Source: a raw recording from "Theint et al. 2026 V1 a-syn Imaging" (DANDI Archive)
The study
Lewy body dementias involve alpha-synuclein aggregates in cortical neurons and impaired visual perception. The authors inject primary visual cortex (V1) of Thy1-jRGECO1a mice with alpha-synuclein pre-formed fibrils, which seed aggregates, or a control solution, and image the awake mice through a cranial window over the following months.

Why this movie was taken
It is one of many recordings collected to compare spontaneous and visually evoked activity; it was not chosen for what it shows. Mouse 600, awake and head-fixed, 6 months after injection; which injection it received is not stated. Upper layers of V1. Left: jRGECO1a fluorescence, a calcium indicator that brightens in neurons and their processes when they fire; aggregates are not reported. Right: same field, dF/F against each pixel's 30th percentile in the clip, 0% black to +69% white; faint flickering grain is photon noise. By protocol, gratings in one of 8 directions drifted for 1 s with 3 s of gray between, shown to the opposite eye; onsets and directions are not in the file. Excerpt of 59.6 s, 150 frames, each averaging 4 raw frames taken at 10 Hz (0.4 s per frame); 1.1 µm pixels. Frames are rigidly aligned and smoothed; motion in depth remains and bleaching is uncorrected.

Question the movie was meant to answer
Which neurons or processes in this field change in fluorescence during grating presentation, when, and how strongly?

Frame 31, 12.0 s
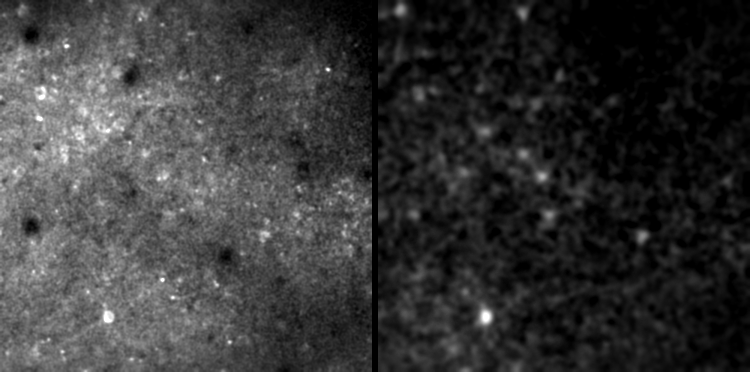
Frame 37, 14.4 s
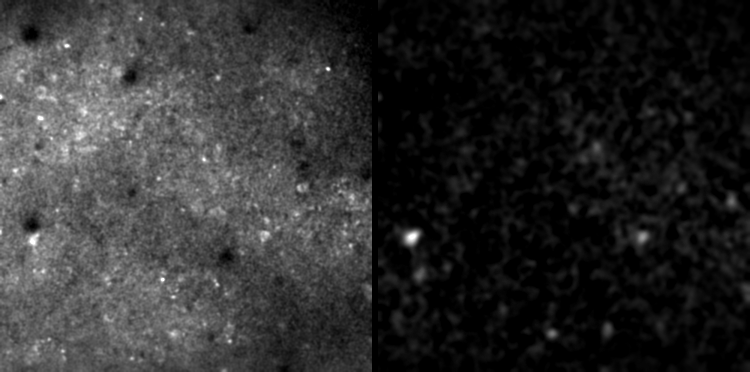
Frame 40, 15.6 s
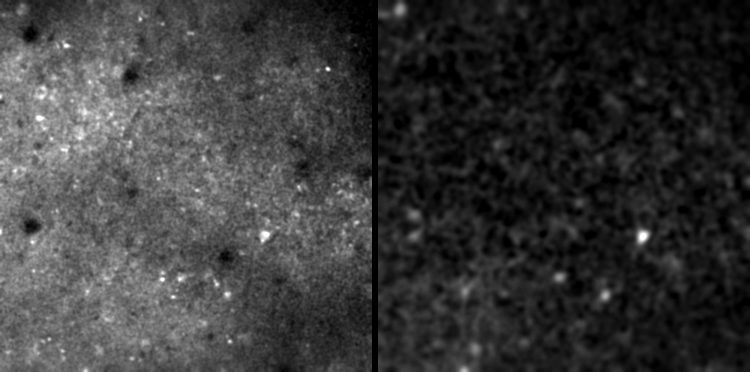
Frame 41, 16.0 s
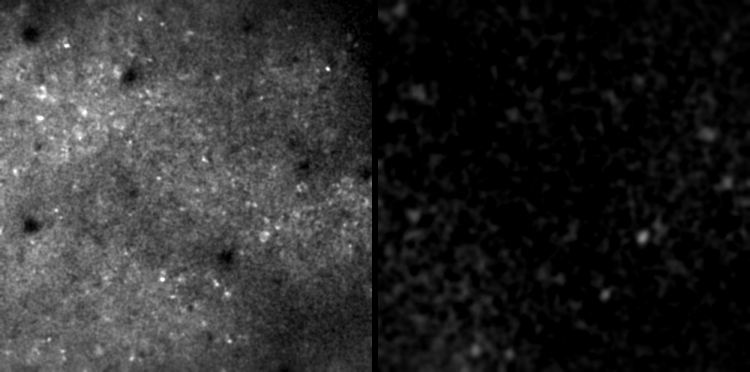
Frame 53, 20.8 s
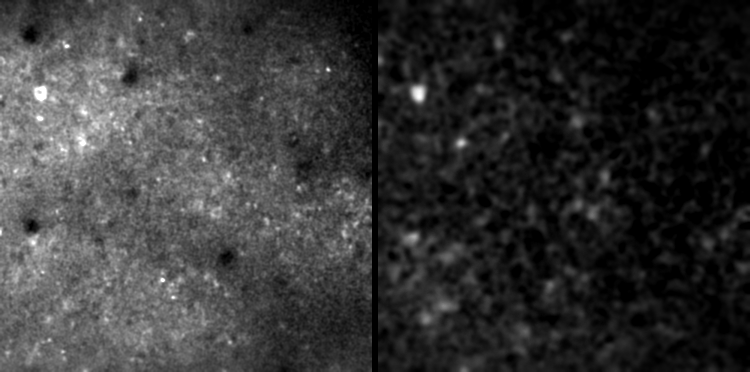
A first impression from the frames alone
A tiny fixed site, probably a process, recurs at one phase of the 4 s cycle more regularly than most somata. Seen: a faint compact spot at apparently the same place in the close-ups at 11.6, 15.2 to 15.6, 23.6, 31.6, 35.6, 47.6, 56.0 and 59.6 s, but not evident in most close-ups at other phases. Nearly all of these times lie within one frame of the neuropil peak (3.6 s modulo 4 s). The notes mention it once, as radiating lines at 15.6 s. Inference: it could be a dendritic branch point, a small out-of-focus cell or an axonal cluster driven on many gratings, so more broadly tuned than nearby somata. It sometimes coincides with the lower-field soma (11.6, 23.6, 31.6, 59.6 s) but also appears when that soma is quiet (15.6, 35.6 s), so it may be a separate cell or a locally driven dendrite. The contact sheets show only selected frames, so the regularity may be overstated.

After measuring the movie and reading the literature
Tiny spot lights up with every 4-second cycle
A 4-5 micrometre spot in the visual cortex of an awake mouse brightened at the same moment of the 4-second stimulus cycle in all 15 cycles filmed, whereas a nearby cell body responded strongly in only four, so it is probably a nerve process driven on every trial, although the stimulus times and directions were not available to prove this.

Stimulus onsets and directions are missing and there is no depth stack, so grating drive, tuning and cell identity are inferences here. What is seen is firm. The first reader picked out a faint spot from selected frames and feared its regularity was overstated. The full trace shows the opposite: a stationary punctum 4-5 um wide brightens once per 4 s cycle in 15 of 15 cycles, by 20-53% above its surround in its core. Folding at 4.0 s explains 73% of its variance; other whole-frame folds from 2 to 6 s explain at most 17%, and none of 5,000 shuffles exceeded 33%. It is one of 4 in 245 active sites that pass in every cycle; the median site passes in 4.

The obvious artefacts fail. The brightening adds light at the resting position, and lateral motion of about 0.2 px carries almost no cycle phase. None of 118 puncta of similar contrast locks comparably, which argues against movement in depth. Subtracting the surround sharpens the locking. Averaging and alignment were identical in the spontaneous movies.

Those movies are the main control. Locking at 4.0 s appears in two of three other grating recordings and in neither spontaneous one, and at no control period. Sites that respond in every cycle are rarer: 3 of 381 in mouse 698, none in the other two grating recordings, and 0 of 512 in spontaneous activity. The same spot could not be sought at 5 months because the field differs.

What is it? The rise takes one to two frames and decays in about a second, as a calcium response to a brief stimulus should. It is separate from the lower soma, responding as well when that cell is silent. The lines at 15.6 s are indistinguishable from grain; faint lines in the cycle average are only suggestive. The likeliest reading is a dendrite of a broadly responsive pyramidal cell, since Thy1-jRGECO1a labels layer 5 strongly. An axonal cluster or the cap of a small cell remains possible.

Several results go against the stronger reading. The other three every-cycle sites here are soma-sized, so regularity is not special to processes. Response size varies more than noise predicts (27% against 13%) and follows field brightness weakly, so the site may still be modulated by direction or arousal. A fixed threshold counted 12 of 15 cycles.

Grating-driven dendritic calcium in mouse V1, including non-selective cells, is published (PMC6974354). The source paper could not be opened. The finding is real but ordinary.

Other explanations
1. Lateral motion: local displacement SD 0.22 px, phase eta2 0.03-0.06, |r| with the site <=0.15; eta2 after motion regression 0.64. About 2%.
2. Stimulus-locked depth motion: not directly measurable. None of 118 puncta of similar contrast reaches eta2 0.5 (median 0.06, maximum 0.24), and the site does not follow the six dimmest frames; image correlation to the mean has r 0.06 with the site. Against: residual correlation of 0.32 with field brightness. About 3%.
3. Monitor light or neuropil bleed: would be diffuse; ring subtraction raises locking from 0.59 to 0.73. About 1%.
4. Process of the lower-field soma: cycle amplitudes r -0.40; the site averages 0.25 in cycles with the soma nearly silent and 0.21 when active. Against: their raw traces correlate at 0.30, through shared phase (residual -0.13). About 3%.
5. Cap of a small or out-of-plane soma or interneuron: this site is 4-5 um, but the other 3 of the 4 sites with 15/15 cycles here are 10-12 um, soma-sized, which speaks against a process-specific property. About 25%.
6. Axon or bouton cluster, local or thalamic: a smoothed bouton or cluster is not excluded. About 25%.
7. Response to onset, luminance change or arousal at each trial rather than the grating pattern: cannot be separated without stimulus files.
(5-7 overlap with the main reading and do not sum with it.)

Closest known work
Nearest: PMC6974354 (passages opened): layer 5 neurons in awake mouse V1 viewing drifting gratings; tuft calcium is highly correlated with trunk and soma, and some neurons are classed as non-selective (OSI <0.3). Same: grating-driven dendritic calcium in V1, including untuned cells. Differs: GCaMP6, soma traced, directions known. What is left as new: only this example with jRGECO1a at 6 months after injection; no new principle.
PMC6181368 (passages opened): Thy1-jRGECO1a lines, V1 layer 2/3 responses to 8-direction gratings, layer 5 expression typically higher than layer 2/3, lysosomal accumulation of jRGECO1a. Differs: somata only, anesthetized; a lysosomal punctum alone would not explain cycle-locked brightening.
PMC8572142, PMC8918919, PMC13476559 (abstract openings only): imaging of thalamic axons or boutons in V1, the axonal alternative.
PMC4460767 (abstract opening only): VIP interneurons in V1 are broadly tuned, the small-cell alternative.

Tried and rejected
Lateral motion, depth motion, neuropil bleed, light leak, and bleaching (site amplitude 0.20 in the first seven cycles, 0.16 in the last seven). Link to the lower soma (rejected). Radiating lines in the single frame (no better than noise) and averaged over cycles (suggestive only). Trial-by-trial coupling with other locked sites (cycle amplitude r 0.07-0.30; residual r up to 0.35 with the top-left site, a check: weak). Matching to the 5-month field (failed). First registration script failed and was replaced in a check.
Processing: the measurements use the left panel, so the 30th-percentile display of the right panel cannot create them. Averaging 4 raw frames, rigid alignment and smoothing were applied alike to the spontaneous movies, which give 0 of 512 such sites. The excerpt limits the count to 15 cycles, and the smoothing widens the apparent size.

